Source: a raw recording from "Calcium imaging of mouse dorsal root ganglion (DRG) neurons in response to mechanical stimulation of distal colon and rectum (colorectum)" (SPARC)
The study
The authors removed mouse colorectum with its spinal nerves and T12 to S1 DRGs still attached, kept them in warm Krebs solution, and recorded DRG neurons while stimulating the colorectum mechanically (distension, mucosal shear) and then chemically. The aim was to characterise the chemosensitivity of colorectal afferents and where they lie among the ganglia.

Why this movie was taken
It is one of many recordings, not chosen for what it shows. It films the L6 ganglion of mouse 20200907 (saline group; sex and age not given) during graded colorectal distension (15 to 60 mmHg, read from the file name). VGLUT2 sensory neurons express GCaMP6f, brighter when calcium rises; only a small share of a ganglion's neurons serve the colon. Widefield. Left: fluorescence, reduced in size. Right: same field, aligned, rise over baseline relative to surroundings (white 6%), lightly smoothed; it hides field-wide changes, and focus shifts, movement or debris can light it up. Rings or crescents there are probably dust. One frame in 7 of 1225 is kept (175), so brief events can be missed. Stimulus onsets, frame times and scale are unknown; complete recordings in the series last about 30 to 35 s.

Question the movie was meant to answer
Do any neurons in this ganglion change their calcium signal during colorectal distension, and if so which, when and how?

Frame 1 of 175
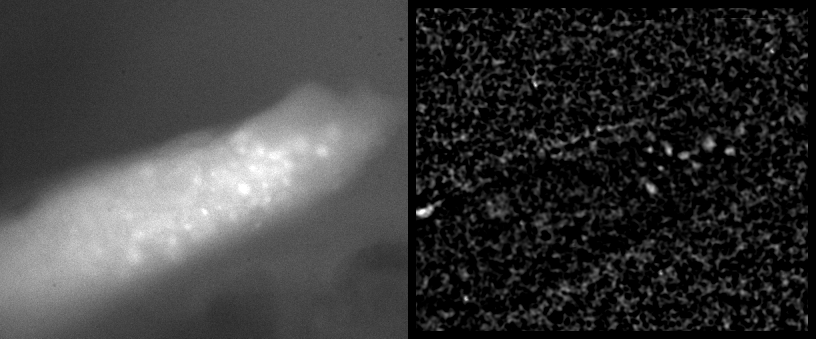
The L6 ganglion holds the cell bodies of sensory neurons, each sending one axon branch to the periphery and one to the spinal cord. The small subset serving the colorectum has mechanically sensitive endings in the gut wall. Stretch depolarises these endings, and spikes travel along the still-attached nerve. From other work, spikes that invade the soma open voltage-gated calcium channels, so GCaMP6f in VGLUT2 neurons brightens within a fraction of a second and fades more slowly. Pressure steps from 15 to 60 mmHg should show which neurons respond and at roughly what threshold.

For now the neurons look mostly at rest. Dozens of somata stand out, densest toward the tapered end and along one flank, over a diffuse glow probably from out-of-focus cells and fibres. Steady brightness reflects indicator amount, resting calcium and depth, so the brightest cells are not necessarily firing. A few spots among the crowded somata near the tapered end already sit above baseline. They could be ongoing activity, but a slight shift or early bleaching of bright cells would do the same. The bright streak at the opposite border, where no distinct soma is evident, is still less certain. No distension response can be claimed yet.

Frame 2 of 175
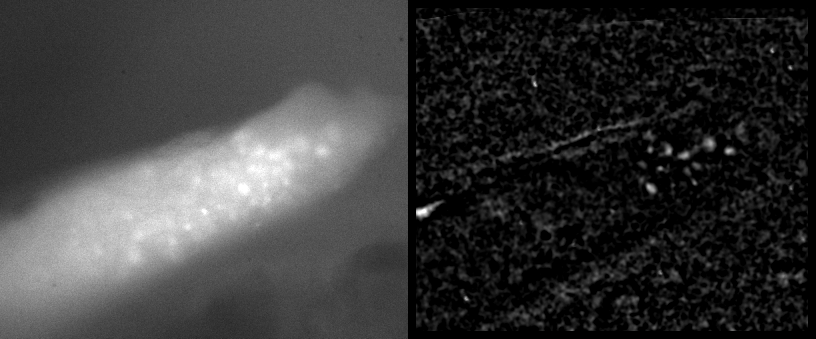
No neuron has clearly begun responding. The same group of somata near the tapered end stays above baseline, with only small differences in its fainter members, and the raw fluorescence of these cells looks unchanged. Their persistence argues against camera noise. It fits calcium that was already raised before this interval, but also bright cells that have yet to bleach, so later decay or renewed rises will have to separate the two.

The clearer change is at the ganglion's edge, where a thin line of apparent gain now runs along the margin beside a dark line. A calcium rise in a soma should fill a compact, rounded body. A paired gain and loss along a boundary instead suggests that the tissue shifted or tilted slightly. The streak at the opposite border has also lengthened along that margin, which makes movement its likelier explanation too. Distension could tug on the ganglion through the attached nerve, but with no known onset that is only a guess.

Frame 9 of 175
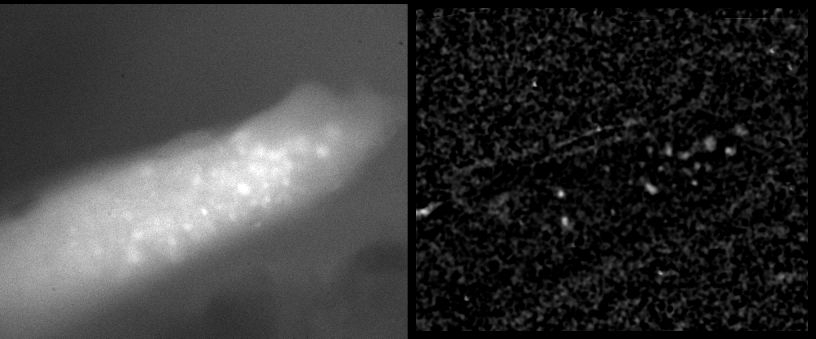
Two neurons in the middle of the ganglion, outside the group near the tapered end, now show the first calcium rises that look like real activity. The first brightens from frame 3, peaks at frames 6 to 7 and is already dimmer. A second soma close by starts at frame 8 and is clear in frame 9. Each gain is compact and rounded, without the paired loss that marked the shifting edge. The first cell's climb and early fall suggest a short burst of spikes loading its soma with calcium, then clearance as firing slows.

The ganglion also moves under the camera over frames 7 to 9, by about half a soma's width, just as the second neuron starts. In other recordings from this mouse, L6 shifts at the same frames, and neurons in L6 and in a motionless L5 brighten then, so this is probably the first pressure step arriving. The second neuron is therefore a candidate distension afferent with a low threshold. The first began too early for that and may be firing spontaneously. The tapered-end group shows no comparable rise, so a burst there now is unlikely.

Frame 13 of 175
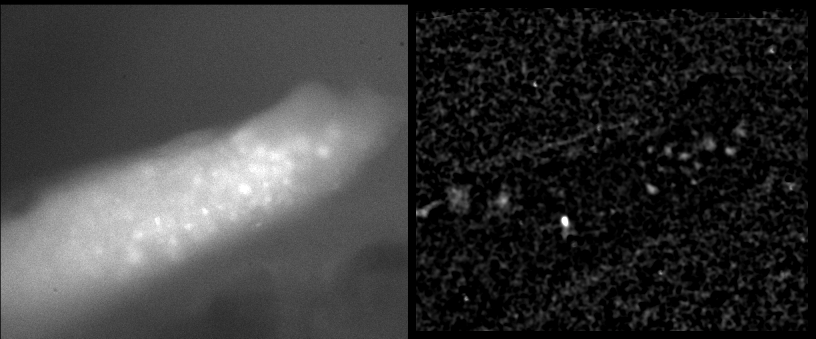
The second neuron's rise is now confirmed. It climbs steeply by frame 10, peaks near frame 12 at about 13% over its surroundings in the raw fluorescence, and is only slightly lower in frame 13. Repeated spikes would hold calcium up like this. The ganglion stays where the shift at frames 7 to 9 left it, so movement does not explain the continued climb. The first neuron has faded to a faint remnant, as expected once a brief burst ends and calcium is pumped out and buffered. A faint extension beside the active soma rose with it and could be its axon or a blurred neighbour.

Two broader, softer patches toward the wide end have also strengthened since frames 8 to 10. They are probably larger or deeper, out-of-focus somata, but a local focus change remains possible. The outer patch starts together with the second neuron, as two afferents sharing a pressure step would. The tapered-end group stays flat or fades, favouring bleaching there.

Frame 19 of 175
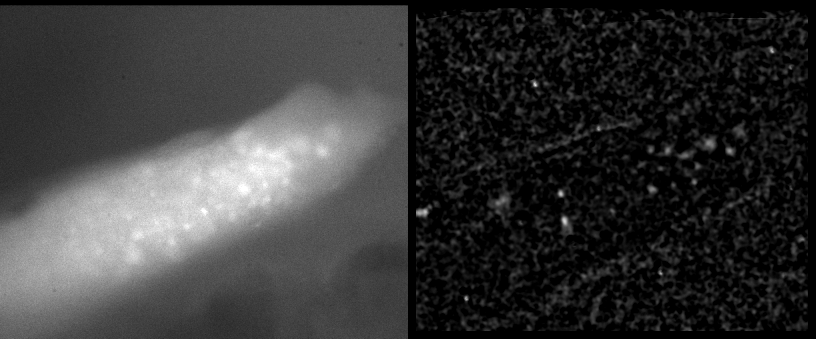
The second neuron is partway through its recovery, and the first one fires again. The second soma is still about 11% over its surroundings at frame 15, drops steeply at frames 16 to 17, and then pauses near 5 to 6% through frame 19. Spiking has probably slowed rather than stopped, so that clearance is partly matched by new calcium entry. The ganglion has not moved back, so the fall is not a movement effect. An afferent that fires hard as pressure rises and adapts while it is held would behave like this, though a burst that simply ran out would look the same.

The compact soma that brightens abruptly in frame 19 lies exactly where the first neuron fired at frames 6 to 7, so it is the same cell. Its second burst comes without any new shift of the tissue, which fits spontaneous firing better than a pressure step. Of the two soft patches toward the wide end, the outer fades almost to background while the inner persists faintly. Their unequal decline fits separate cells, though local focus remains possible. The tapered-end group shows no clear new response.

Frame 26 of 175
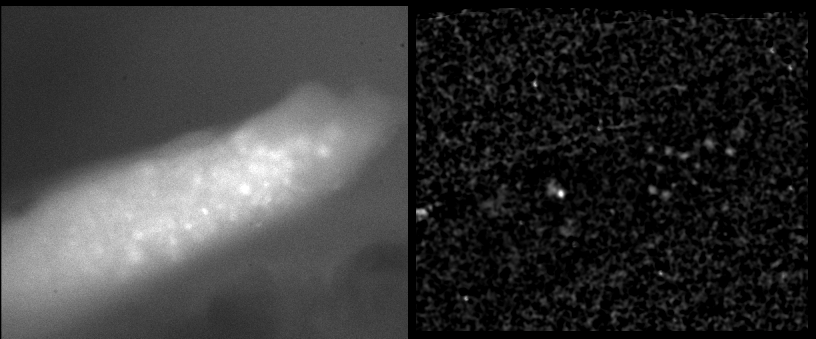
The first mid-ganglion neuron starts a third and stronger burst, while the second returns to rest. The first soma, which fired at frames 6 to 7 and again at 19 to 20, sinks to a faint level by frame 23, then climbs steeply from frame 24 and is bright in frame 26. Renewed spiking before its calcium had fully cleared would explain this. The second soma, the one that rose with the shift at frames 8 to 9, fades from frame 21 and is near baseline by 25.

The two cells thus follow unrelated courses while the ganglion holds its displaced position. The second behaves like an afferent that has adapted to a held pressure step. The first keeps bursting with no matching tissue shift, so spontaneous or intrinsically patterned firing is likelier than coding of pressure.

A softer body beside the bursting soma rises modestly over frames 22 to 26, making a blurred neighbour likelier than an axon. The inner soft patch toward the wide end weakens. In the tapered-end group, one extra spot in frame 26 needs confirmation.

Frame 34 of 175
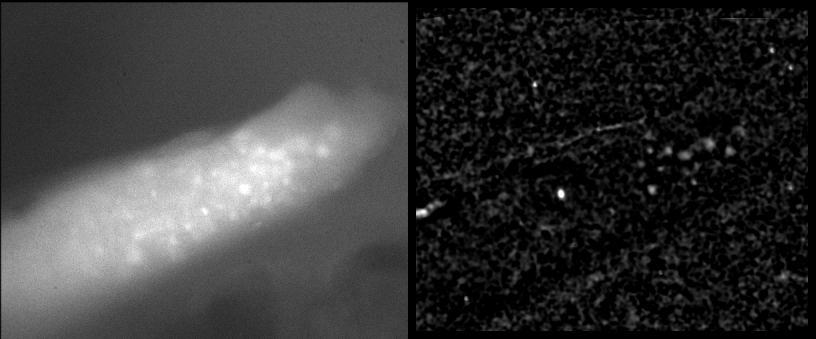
The first mid-ganglion neuron is probably still firing, and its calcium is topped up before it clears. Its soma stays bright throughout, shrinks slightly around frames 29 to 30, then recovers to its brightest by frame 33, about 12% over its surroundings. That fits a short lull followed by more spikes, making this its longest activity so far. The softer body beside it fades from frame 29 and is essentially gone by frame 31, so it is probably a separate, blurred neuron with a brief rise.

From frame 32 the ganglion slides back most of the way to where it began, and the margin line, border streak and several tapered-end spots re-emerge with it, so those spots are not convincing responses. If the earlier shift was a pressure step, this is probably its release. The bursting neuron fires on through it, again unlike a pressure sensor.

The soft extension beside the now silent second neuron does follow the step: it has stayed modestly raised since frame 9 and is lost at frame 34, one to two frames after the slide. That lag suits calcium clearing in a slowly adapting afferent, though refocusing cannot be excluded.

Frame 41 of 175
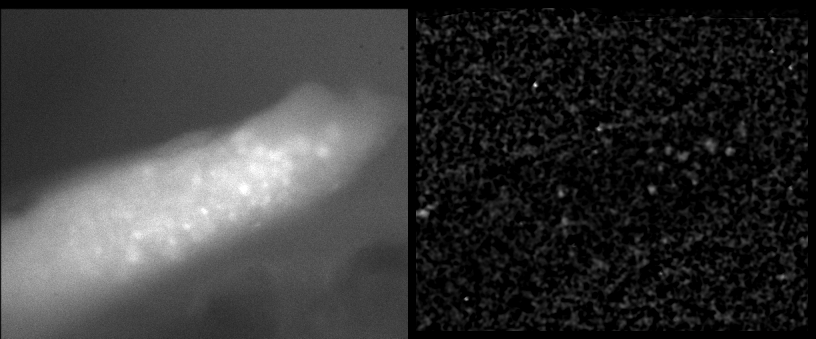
The first mid-ganglion neuron is coming out of its third and longest burst. Its soma is still about 9% over its surroundings at frame 35, declines through 36 to 39 and remains about 4% up at 41. Spiking has probably slowed, leaving calcium to be pumped out and buffered. At the usual recording length it loses half its signal in about a second. Most of this happens while the ganglion lies still after sliding back, so movement is an unlikely cause.

The ganglion then shifts again, in the same direction as at frames 7 to 9 but farther: in frames 40 to 41 dust specks slide relative to the aligned tissue, meaning the tissue moved under the camera. Other L6 recordings from this mouse shift at the same frames, so this is probably the second pressure step. The faint spot that appears nearby lies exactly on the second neuron, which is therefore starting to respond again. The soft body beside that neuron begins to rise with it. The tapered-end spots, margin line and streak weaken together, supporting a shared movement or focus cause.

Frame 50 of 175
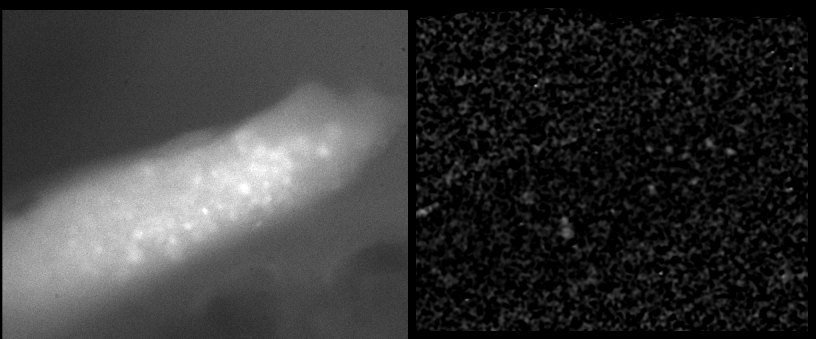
The second neuron answers the second shift, more weakly than the first. Its small soma is 4 to 6% over its surroundings from frame 42 to 48, less than half its first peak, and is fading by 50 although the ganglion stays displaced. Spikes early in a held pressure step, followed by adaptation and clearance, would explain this. Its two responses start about 32 frames apart, each with a shift of the tissue, which makes chance less likely. The smaller second response does not favour simple coding of climbing pressure, though incomplete recovery could reduce it.

The softer body beside it rises by frame 42 and holds through 50 while the small soma declines. Two cells responding on different courses would explain this, supporting a slowly adapting neighbour over an axon. Tapered-end spots are dim in frames 44 to 45 while the pair is strongest, so movement is an unlikely sole cause.

The first neuron, which burst before and after the earlier shift, simply fades to near baseline. The outer patch toward the wide end flickers up around frames 41 to 44, too weakly to judge alone. Another soft patch toward the wide end in frames 49 to 50 needs confirmation.

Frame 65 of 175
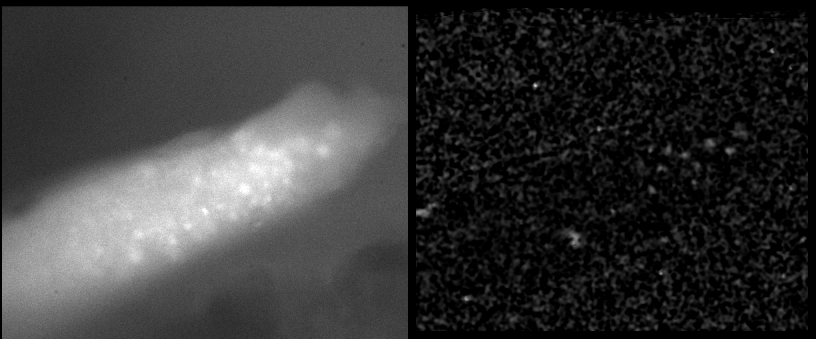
A new softer neuron joins the mid-ganglion group, while the second neuron stays silent. Its body lies just beyond the soft body already active beside that neuron, rises from about frame 51 and reaches roughly 3 to 4% over its surroundings by frame 59. Low-rate firing that builds slowly would explain this. If the shift at frames 40 to 41 was a pressure step, this cell answered about two seconds late, so its link to pressure is uncertain. The nearer soft body holds its signal to frame 65, as a slowly adapting afferent would under held pressure.

A separate small soma between the first and second neurons is bright in frames 59 to 60 and nearly gone by 63, consistent with one brief burst. It matches neither earlier responder, and no shift accompanies it, so it may be spontaneous. The soft patch toward the wide end strengthens by frame 53 and is gone by 57: a short rise in a deeper neuron, or a focus change.

At frame 65 the ganglion slides partway back, probably as pressure is released. Tapered-end spots and the margin line become visible again with it, so tissue movement is likelier than recruitment there.

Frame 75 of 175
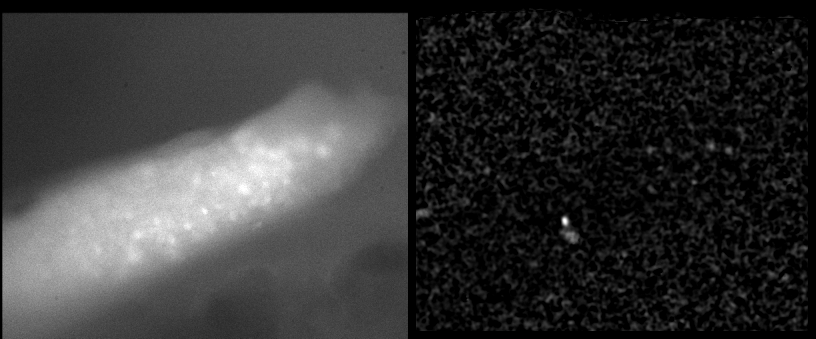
The second neuron responds a third time, again as the ganglion shifts. Its compact soma is at baseline through frame 73, rises at 74 and is about 9% over its surroundings by 75. It occupies the same place as the soma that rose at frames 9 and 41, so the three onsets are evenly spaced, about 33 frames apart. The shift, over frames 73 to 74, is the third in the same direction and larger than the two before. Other L6 recordings from this mouse shift at these frames too. A third, higher pressure step is the simplest cause of both.

The softer bodies beside it are recruited with it. The nearer one had dropped to baseline by frames 68 to 69, a few frames after the ganglion slid back, so it behaves as if it follows pressure. The farther one had faded more slowly and only partly between the steps, and now climbs again.

The tapered-end spots and margin line, which strengthened around frames 67 to 70, are weaker or gone, so the gain is local to these neurons. Movement alone would not brighten one compact soma by so much.

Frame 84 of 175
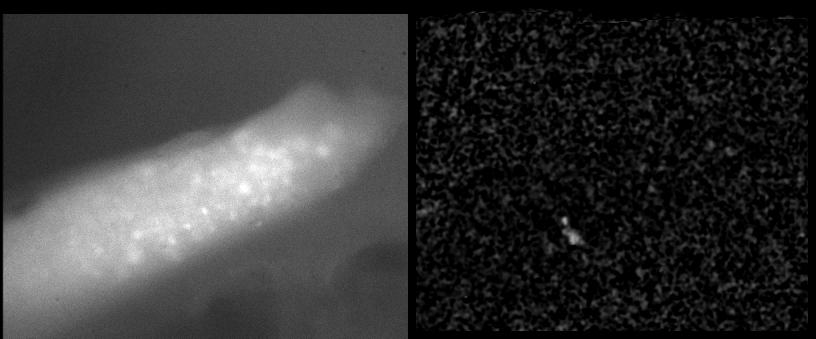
The second neuron has fired a genuine third burst and is now recovering. It is fullest through frames 77 to 80, about 12% over its surroundings, still near 8% at 82, then about 4% by 84. Spikes probably kept calcium entering for about a second, at the usual recording length, before firing slowed and clearance took over. The ganglion holds its displaced position throughout, so the neuron is recovering while the presumed pressure step continues: it adapts. The peak is close to that of its first response and about twice the second, so response size does not simply follow the order of the steps.

The farther soft body stays raised at roughly 4 to 6% and is the stronger of the two by frame 84. Continued firing or slower clearance could explain this, and the different courses favour separate neurons with different adaptation.

The outer patch toward the wide end is weakly raised around frames 75 to 80, as it was after the two earlier shifts. The tapered-end spots fade while the compact soma is strongest, so movement is an unlikely main cause of its burst. No wider recruitment is evident.

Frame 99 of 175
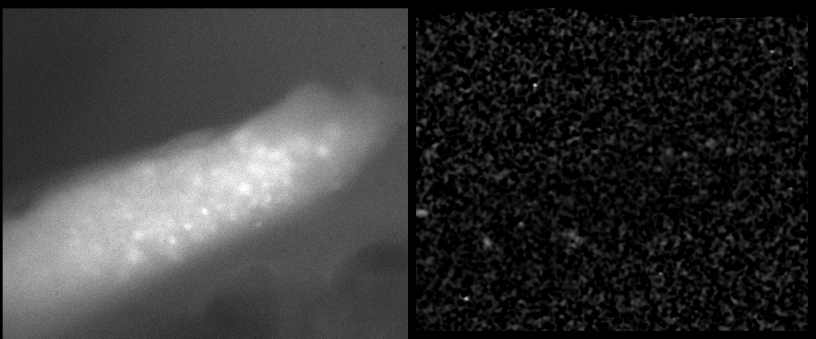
The softer mid-ganglion neuron outlasts its neighbour and fires for most of this interval. The compact soma is nearly gone by frame 87, flares briefly at 89 and then stays lost. The softer neuron instead climbs slowly, to about 7% over its surroundings at frames 90 to 95. Calcium that was merely being cleared should have fallen over those roughly 2 seconds (at the usual recording length), so continued spikes must have kept replenishing it. A slowly adapting afferent under held pressure would do this.

The neuron then dims from frame 96 and is down to 1 to 2% by 99, just as the ganglion slides back at frames 97 to 98. That match suggests its firing ended as pressure was released. The first dimming comes about a frame before the slide is clear, so some slowing may have begun earlier, and refocusing could exaggerate the drop.

A faint patch toward the wide end strengthens gradually from about frame 87 and is clearest at 99. It began before the slide, so a weakly firing neuron is possible, but it needs confirmation. No wider recruitment appears.

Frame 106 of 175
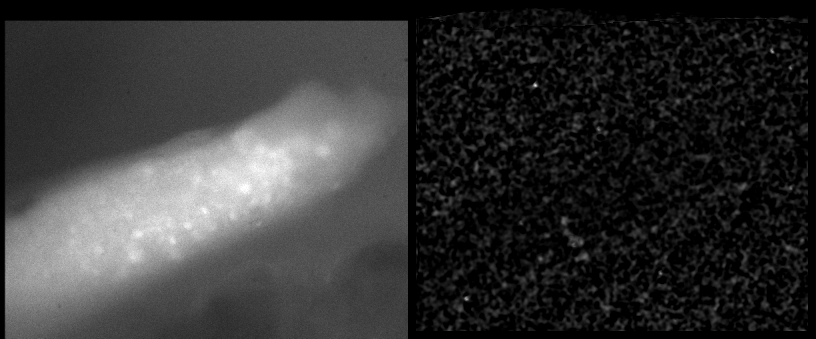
The mid-ganglion group falls quiet after the ganglion's return, ending the softer neuron's long activity. Its signal lingers through frame 101, looking slightly more compact at 100 to 101, then drops to a weak remnant by 103 and is near background at 104 to 105. A few last spikes may have slowed the decline, but that gain is barely above the flicker. The nearer soft body is lost by frame 101. Firing has probably stopped, leaving clearance to bring calcium back to rest.

The faint patch toward the wide end persists only to frame 100 and is lost by 101, so it was not a sustained response.

In frame 106 the ganglion makes its largest shift yet, more than a soma's width within one frame and in the same direction as at frames 8, 40 and 73. The spacing is again about 33 frames, so this is probably a fourth pressure step. Several weak spots appear at once in and around the group. One lies on the compact neuron that answered all three earlier shifts, which makes a new response plausible there. The others are faint, scattered and rest on one frame, so displaced or refocused somata are at least as likely.

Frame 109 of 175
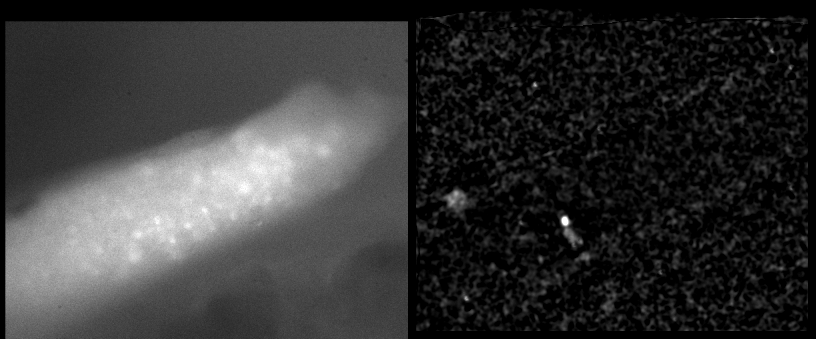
The compact mid-ganglion neuron responds a fourth time, so one of the weak spots I doubted at frame 106 was its start. Its soma climbs to about 8% over its surroundings by frame 107 and 12% by 109, at least as steeply as before, and stands out in the raw fluorescence. That is fast enough for spikes opening somatic calcium channels. It has now brightened at every one of four evenly spaced shifts, the first and presumably lowest included, as a low-threshold distension afferent would. In earlier work from a similar preparation, low-threshold afferents responded to all four steps from 15 to 60 mmHg [PMC6513768]. The softer neuron beyond it strengthens much less.

Toward the wide end, a broad, soft patch emerges at frame 106 and grows through 109. It lies where the outer patch rose at frames 8 to 13, so it is probably the same large or deep neuron responding again, though refocusing after the shift could help reveal it.

The tapered-end somata dim abruptly with the shift, and some faint spots near the active group appear with it. Those changes suggest that the plane of focus moved, but they are small beside the compact neuron's gain.

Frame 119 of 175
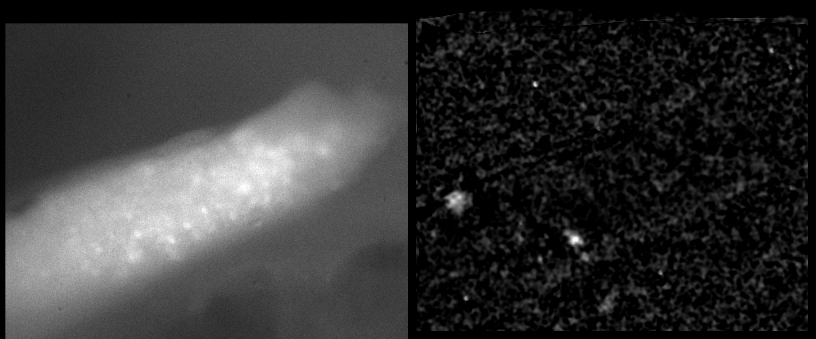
Activity passes from one mid-ganglion neuron to its neighbour. The compact soma stays saturated through frame 112, shrinks by 114 and is nearly gone by 119. At the usual recording length that recovery takes just over a second, as in its earlier responses, and the ganglion stays displaced throughout, so the neuron has adapted while the presumed pressure step continues. The softer neuron does the opposite. After a small early rise it dips at frames 110 to 112, then climbs to its strongest yet, about 8% over its surroundings, at 117 to 119. Opposite courses in adjacent somata show two separate neurons and rule out a shared focus change as the main cause. A higher threshold or endings that load more slowly could explain the delay, but so could independent firing.

The broad patch toward the wide end strengthens to about 5% and holds, now for over 2 seconds. It was raised only briefly after the earlier shifts, so stronger stretch may now be driving steady firing in a large or deep neuron. Refocusing after the shift at frame 106 could also persist. The tapered-end group stays quiet.

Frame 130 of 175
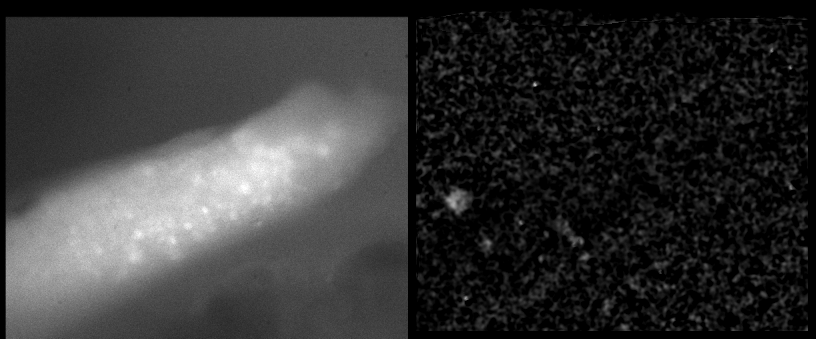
The softer mid-ganglion neuron is recovering from its burst, while the cell toward the wide end stays raised. The softer body is still bright at frames 119 to 124, drops by 125 to 126 and is only a faint, irregular remnant by 128 to 130. This starts while the ganglion is still fully displaced, so firing probably slowed under held pressure, sooner than in its previous, longer response. A few late spikes may have slowed the fall, or this cell may clear calcium more slowly than the compact one. The compact soma does not fire again.

The broad patch toward the wide end barely changes until frame 129, and has now lasted more than 4 seconds. That suits a large or deep neuron firing tonically, as a slowly adapting afferent would under held pressure, but a persistent focus change would look just as steady.

At frame 130 the ganglion slides back, probably as the fourth step is released. Most of the softer neuron's decline came before this, so movement did not cause it. A faint spot between the two active sites, hinted at by 128, is clearer after the slide and needs confirmation.

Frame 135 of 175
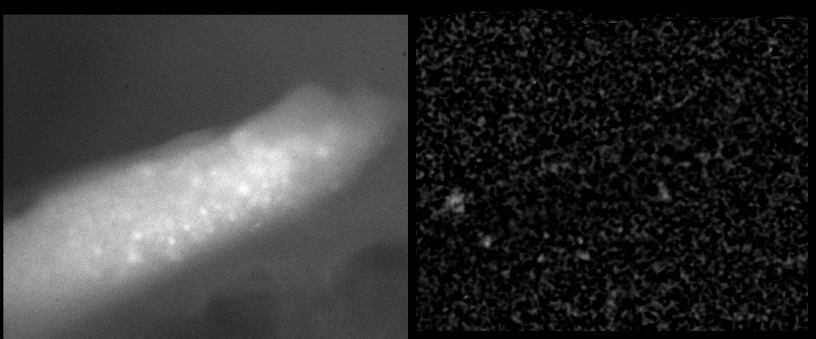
The neuron toward the wide end starts to recover once the ganglion has moved back, while the mid-ganglion group returns to rest. The broad patch falls from nearly 5% over its surroundings at frame 129 to about 2% by 135, losing half its signal in roughly a second at the usual recording length. Firing that stops when pressure is released, followed by clearance, would give this gradual fall. A pure focus change should have dropped at once with the slide at frame 130, although slow resettling of the tissue could mimic some of it.

The softer mid-ganglion body loses its last irregular remnant by frames 134 to 135, completing its recovery. The faint spot between the two active sites persists in every frame without clearly growing. It is therefore more than flicker, and could be a weakly firing neuron or a soma revealed by the slide.

A small, elongated gain appears at frame 134 beside the crowded tapered-end somata and remains at 135. A gain at about the same place was briefly visible at frames 87 to 88, so one neuron may be firing occasional short bursts there, but bright neighbours make this region prone to movement artefacts.

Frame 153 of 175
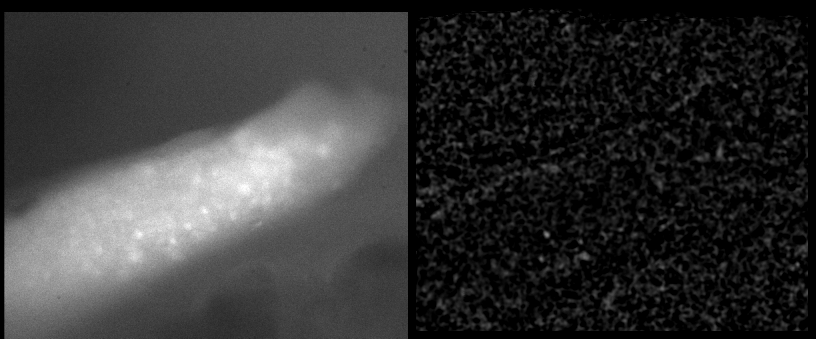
The signal toward the wide end now completes its return to baseline, and no mid-ganglion neuron starts a new burst. Its broad patch dims and loosens by frame 138, is only a diffuse haze by 141 to 144, and is lost by 147. Together with the fall that began after the slide at frame 130, this makes a smooth recovery over about 2 to 3 seconds at the usual recording length, as expected when firing stops and calcium is cleared. The margin line and a streak along that flank return from frame 141, so a slight focus change may have hastened the end.

The faint spot between the active sites does grow, becoming compact and brighter at frames 136 to 140, fades by about 146, and then rises briefly again at 148 to 150. Two separate rises without a matching shift make a weakly firing neuron likely, active after the presumed release of pressure. The elongated gain near the tapered end is gone by 138, consistent with a brief event.

Around the mid-ganglion group only weak, steady spots remain. Several stepped up with the large shift at frame 106 and have stayed since, so they probably reflect where the tissue settled more than calcium.

